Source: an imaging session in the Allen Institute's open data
# One grating, many responses: gaze and running change which cells answer in mouse visual cortex

For 27 minutes a mouse saw the same moving stripes 2,239 times. The experiment assumes that such repetition gives the visual cortex a fixed input, against which a mistimed stimulus will stand out. In this animal the input was fixed only on the screen. The stripes pulled the eye slowly sideways, and a few degrees of drift were enough to hand much of the response from one set of neurons to another. The mouse was also a near-constant sprinter, and each time it paused the active cells changed again. Both exchanges altered individual cells far more than the average activity of the cortex.

## The circuit and the experiment

The primary visual cortex (V1) receives signals from the eye through the thalamus, chiefly in layer 4, and passes them to layers 2/3 and 5 and on to neighbouring areas such as the lateromedial area (LM). Each neuron watches a patch of the visual field, its receptive field, which moves when the eye moves. Some neurons, classically called simple cells, need a light or dark stripe at a particular place in that patch. Complex cells tolerate shifts.

The mouse, a 14-week-old male, was head-fixed on a running disc with no task or reward. Its neurons, excitatory and inhibitory alike, made the calcium indicator jGCaMP8s, concentrated in their cell bodies. The Allen Institute's OpenScope project imaged 1,506 of them, 745 in V1 and 761 in LM, at depths near 70, 190, 300 and 395 µm. These depths are taken here as layers 1, 2/3, 4 and 5. Activity is given as the percentage change in fluorescence (ΔF/F), or as firing estimated from it.

In the main, **regular block**, a full-screen grating moved horizontally at 50° per second for 0.37 s, followed by 0.33 s of grey. About 6% of cycles broke the rhythm with a shorter gap, a longer gap or an omitted grating. A later **irregular block** showed the same grating after unpredictable gaps. **Mixed blocks**, before and after the regular one, kept the rhythm but varied the direction of motion. The session also included continuous visual flow, a noise film and small patches for locating receptive fields.

The earliest V1 responses were halfway to their peak about 85 ms after grating onset. Responses depended on grating direction in 74% of layer 2/3 cells, 93% in layer 4 and 97% in layer 5, but in only 35% of the sparse, dim cells of layer 1. Responsiveness is known to rise with depth (O'Herron et al., 2020, eNeuro). The mouse ran for 88% of the 73 minutes and covered about 2.6 km, with a median speed of 74 cm/s.

All measurements below come from this one session. Other work is named where it is used.

## 1. The stripes drag the eye along

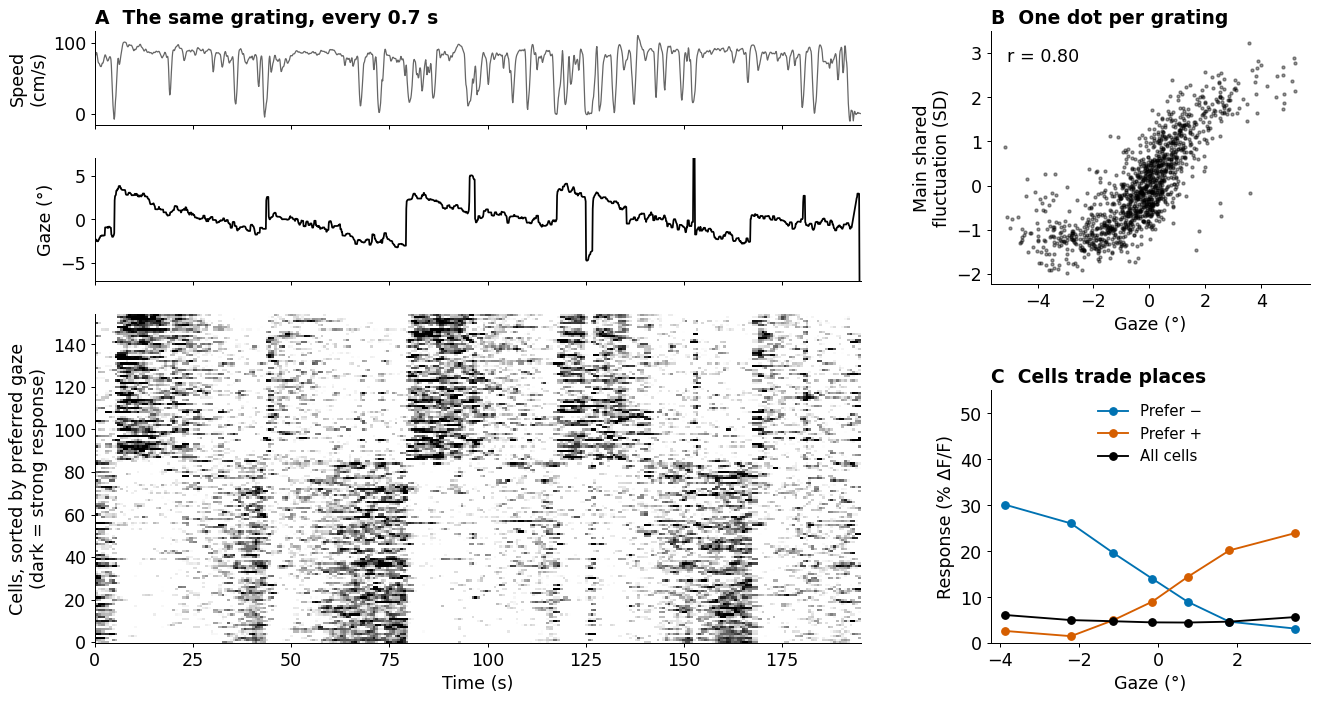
During the regular block the eye traced a slow sawtooth (panel A). It crept at about 0.1° per second, typically for 25 s, and then jumped back. In 45 of 47 long fixations the creep followed the stripes, whose direction relative to the eye is inferred from the response timing in section 3. The jumps, or saccades, included brief glances out and back. They measured about 5°, and 79% of them came while the mouse was moving below 50 cm/s, a state that filled only 26% of the block.

The drift depended on the stimulus. It kept its direction in 10 of 12 fixations in the irregular block, but in only 9 of 29 when grating directions were mixed. It reversed in all 14 fixations during the continuous flow, which excited cells preferring the opposite motion. One result does not fit neatly: the eye also drifted the original way, just as fast, in 16 of 21 fixations during the film.

This is probably a faint optokinetic reflex, the following movement that steadies the retinal image. The reflex is known to start in retinal cells that detect slow motion (Harris and Dunn, 2023, eLife), which would explain why these fast stripes moved the eye at only a five-hundredth of their own speed.

## 2. A few degrees of gaze change which cells respond

Among 1,311 ordinary gratings seen during fast running, the largest fluctuation shared across cells followed horizontal gaze, with a correlation of 0.80 (panel B above). Its correlation with running speed was −0.18, with pupil size −0.04 and with time in the block 0.03.

Gaze helped predict the responses of 53% of all cells on held-out trials. Of the 382 cells strongly driven by the grating (a mean peak above 10% ΔF/F), 62% changed their response at least twofold between two gaze positions only 5.5° apart. Some gained and others lost (panel C), so mean V1 activity was 6.4% at one position and 6.3% at the other, dipping to 5.5% in between. The pattern across V1 cells, however, correlated only 0.35 between the two positions, against 0.97 between separate visits to the same position. The pattern switched within about a second of a saccade. The population gave away the direction of gaze with a typical error of half a degree, about half that of a blind guess.

This exchange creates what look like cell assemblies spanning two areas. Among the 175 most gaze-sensitive cells, V1–LM pairs that favoured the same gaze fluctuated together, with a mean correlation of 0.24. Pairs favouring opposite gaze fluctuated in opposition, at −0.19. With gaze accounted for, these values shrank to 0.07 and −0.04. Most of their apparent partnership came from looking through the same eye.

Gaze does not explain most variability. The shared fluctuation held 5% of the total trial-to-trial variance, ten times the chance level, and gaze explained 5–6% in the median strongly driven cell. A preprint on marmosets reports that small eye movements account for nearly all shared variability in foveal V1 (Ressmeyer et al., 2026, bioRxiv). This mouse, with no fovea, shows a milder form.

## 3. Many V1 cells wait for their stripe

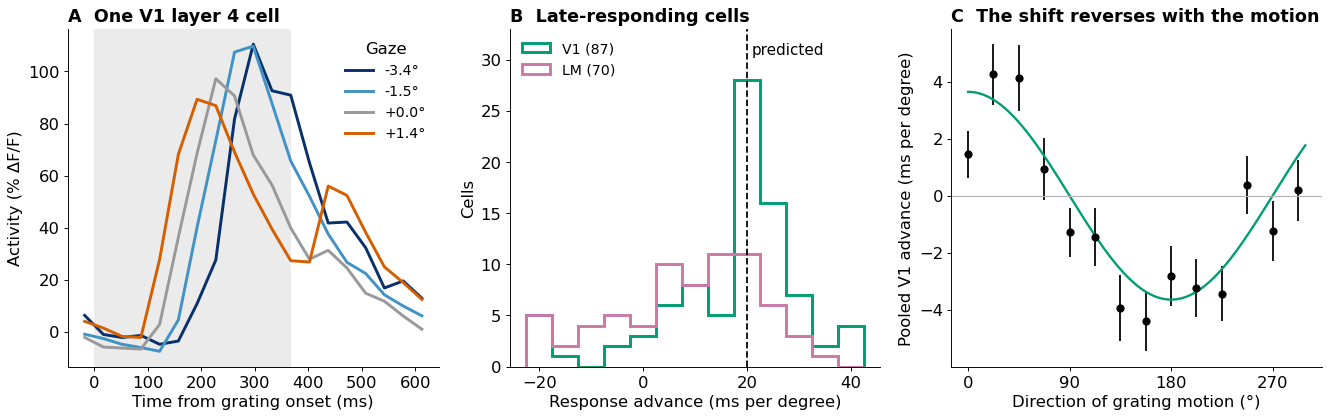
Gaze could act through a signal about eye position, or simply by moving the image on the retina. The second account makes an exact prediction. Stripes travelling at 50° per second cross one degree in 20 ms. If the eye turns one degree toward the oncoming stripes, a cell waiting for a particular stripe should fire 20 ms earlier.

V1 cells did just that (panels A and B). Among 87 cells that responded during the grating but more than 150 ms after its onset, 77 shifted the same way, and the median advance was **19 ms per degree**. The degree scale came from independent data, namely how far receptive fields moved with the eye during mapping. Cells that responded within 120 ms shifted by only 4 ms per degree, and about 50 that responded after the grating ended hardly shifted at all, as expected if they mark its appearance and disappearance.

In the mixed blocks, the shift changed sign when the stripes moved the other way and faded when they moved vertically (panel C). Across 14 directions it followed the expected cosine with a correlation of 0.90. That coarser measure pools early and late cells and is much smaller, so it confirms the sign but not the size. Gaze also had much less hold on cells when the screen was grey: their correlation with it fell from 0.21 during a grating to 0.08 in the gap that followed.

The likely reason that gaze changes response size as well as timing is that the grating is so brief. It always starts in the same position and completes only three-quarters of a cycle. A small turn of the eye can therefore move a simple cell's preferred stripe into or out of the presentation altogether.

LM was less tied to stripe position. Its 70 late-responding cells advanced by a median of 11 ms per degree, and its population pattern survived the 5.5° shift better than V1's (0.50 against 0.35). This fits LM pooling V1 inputs with different preferred positions. The difference is one of degree: late in the grating, LM reached 14 ms per degree against 20 in V1.

## 4. Running exchanges one population for another

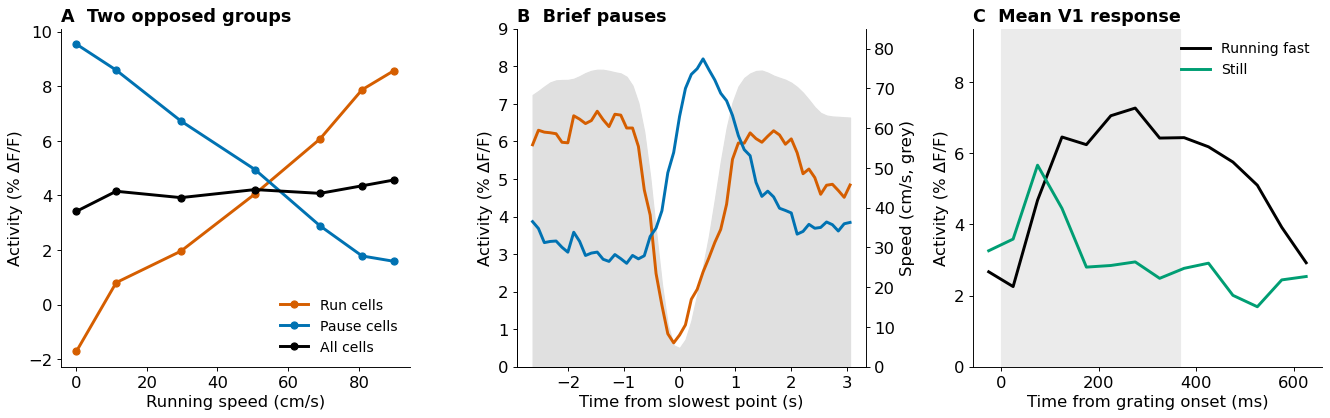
Running is usually said to amplify visual cortex. In the regular block it raised fluorescence in 38% of cells and lowered it in 34% (25% and 40% for estimated firing). These "run cells" and "pause cells" are the two sides of a continuous distribution, and they were intermingled in both areas and at every depth. Deep LM leaned furthest toward pause cells, at 46%. Cells of both signs are known from larger surveys (Christensen and Pillow, 2022, Nature Communications).

From standing still to running above 60 cm/s, the estimated firing of run cells rose 3.6-fold and that of pause cells fell to a quarter, on held-out data. Total estimated firing changed by 5% or less, but only when averaged over the whole cycle. Running raised it by about 30% during gratings, mostly in V1, and cut it by about 40% between them. In the mixed blocks the total rose by 20%, so the balance was not a fixed property of the circuit.

Mean fluorescence rose from 3.1% at rest to 4.4% at a slow walk, then stayed level, while both groups kept changing up to 90 cm/s (panel A). The activity pattern at rest differed sharply from the pattern during running. The correlation was below 0.2 in V1 and about zero in LM (0.4 and 0.2 for estimated firing), against about 0.9 or more within either state.

The mouse made 323 brief pauses, typically 1.3 s long. Run cells fell in step with the disc, and pause cells rose about 0.4 s later (panel B). In V1, running both strengthened and prolonged the visual response (panel C). At rest, activity reached a similar early peak but started higher, so its initial rise was only half as large. Sustained activity was 2.8% at rest against 6.7% at speed.

The two groups differed in their need for a stimulus. Around the long gaps of all blocks, speed raised run cells from 3% to 12% during gratings, but only from 2% to 4% on grey. It lowered pause cells either way, from 9% to 3% during gratings and from 11% to 2% on grey. A plausible reading is that running amplifies visual drive in one group while steadily inhibiting the other, though inhibition was not measured.

Gaze and pupil size do not explain the split, since 97% of these cells kept their sign when both were accounted for. Brain movement is an unlikely cause: pause cells produced clear calcium transients, run cells needed the grating, and the surrounding tissue's signal moved by about 1% or less. A cell's relation to speed was stable between halves of the block (correlation 0.93) but carried over only partly to the film (0.44), so it depends on what the cell is seeing.

## 5. A fifth of the cells climb when the grating fails to come

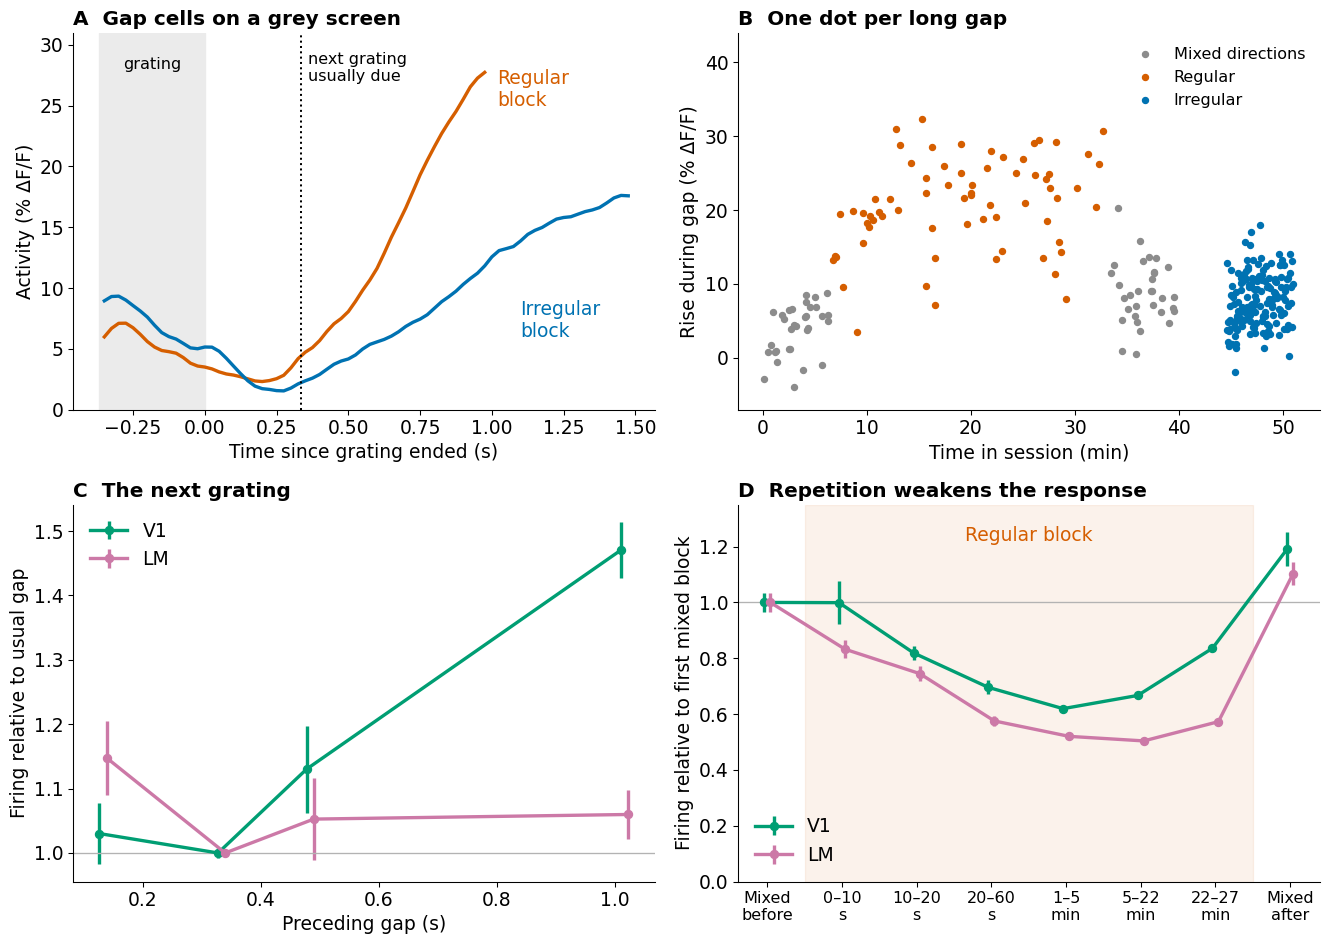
When the screen stayed grey for a full second, 331 cells (22%) became steadily more active. In 207 of them, activity exceeded anything they reached in the average ordinary cycle. These "gap cells" were about equally common in V1 and LM and more common at depth: 16% in layer 2/3, 21% in layer 4 and 33% in layer 5.

They gave no brief burst at the moment the grating was due. They climbed from about that time, were halfway up 0.7 s after the last grating ended, and were mostly still near their peak when the next one arrived (panel A). This was no replay: the pattern across cells was unrelated to that evoked by the grating (correlation −0.08).

Context mattered. On held-out gaps, the rise was 21% ΔF/F in the regular block and 8% for the same stretch of grey in the irregular block. Choosing cells in the regular block favours that result, but even cells chosen in the irregular block rose more in the regular one, 18% against 13%. The difference held during steady, fast running. It also built up with exposure (panel B): the rise was 13% at the first long gap, 16% over the first five minutes and 23% thereafter.

This resembles a learned expectation, but gap cells still climbed when timing was unpredictable. There they climbed higher when more gratings had come in the preceding seconds (correlation 0.2–0.3), as adaptation would predict. In the rhythmic mixed blocks, where omissions followed other gratings, they rose by only 4% and 8%. Those blocks had gap cells of their own, however, half as many (11% of cells), which rose by 17%. Dense repetition of one grating thus recruited more cells but was not needed for the climb.

Inhibitory VIP neurons are known to ramp during omissions (Garrett et al., 2020, eLife), but the gap cells here are too numerous to be that rare type alone. Huang et al. (2026, Science Advances) found that ramps in medial visual and parietal cortex were alike under fixed and jittered timing, and attributed them to recovery from the stimulus. This session shows a difference between contexts, but its irregular block also delivered gratings 40% less often and came later. My guess is that gap cells rebound from suppression by the grating, and that dense repetition strengthens the rebound. A true timing prediction remains possible.

## 6. Mistimed gratings cause little surprise, and repeated ones weaken within a minute

A grating that came 0.2 s early raised the estimated firing of grating-driven cells by only 3% in V1 and 15% in LM, each with a standard error of 5–6% (panel C above). Across all cells the increase was 14%, much like the 12% seen in the irregular block, where an early grating broke no rule. A grating 0.15 s late had no clear effect.

After a full second of grey, the two areas parted. Estimated firing rose by about 50% in V1 but by only 6% in LM. The irregular block gave a similar ordering, 37% against 13%, and fluorescence itself also showed the V1 advantage. Since most of the V1 boost appeared without a broken rhythm, it probably reflects recovery from short-term adaptation, perhaps at thalamic synapses.

Repetition itself weakened the response (panel D). At matched speed and gaze, driven cells began the regular block firing almost as strongly as they had to the same grating in the mixed block. Most of the decline came in the first minute. Over the next four, their estimated firing was 38% lower in V1 and 48% lower in LM, and their fluorescence a quarter lower. This looks like adaptation to one direction: just after the block, other directions drew 1.6 times their usual response, while the first three returns of the repeated one drew 0.8 times.

The loss neither deepened nor lasted. The rise evoked in driven cells grew from 11.6% ΔF/F in the block's first five minutes to 14.6% in its last five. Later, in the second mixed block, activity for the repeated direction was 34% higher than in the first, and the other directions had also gained 12–49%. The pupil widened over the same period, so rising arousal may contribute to this general growth.

## 7. On a grey screen, cells keep their partners

The session had no long blank period, but the later parts of 286 long gaps provide 135 s without a stimulus. There the largest shared fluctuation followed running speed, with a correlation of 0.86. With speed, pupil size and gaze accounted for, the average pair of cells was nearly independent: 0.018 within an area and 0.013 between areas.

The weak remainder had structure. Pairs within an area that fluctuated together on grey also tended to do so during gratings (correlation across pairs 0.21, against zero for shuffled data). The 1% of pairs with the most similar responses to the film had a grey-screen correlation of 0.09, five times the average. These cells lay more than 30 µm apart, so overlapping images are an unlikely cause. Shared inputs, or connections between similarly tuned cells, probably link them. These brief gaps still carry the after-effects of gratings and may differ from true rest.

## What this cortex was doing

In this mouse, V1 and LM kept changing the cells that carried their activity. Stripe position on the retina chose among the visually driven cells, running speed shifted activity between two opposed groups, and a long gap released a further, overlapping set. Repetition weakened the response to the grating and strengthened the climb in its absence. Whether other mice behave alike is open, because this one ran so much that most of its resting data came from three short stops.

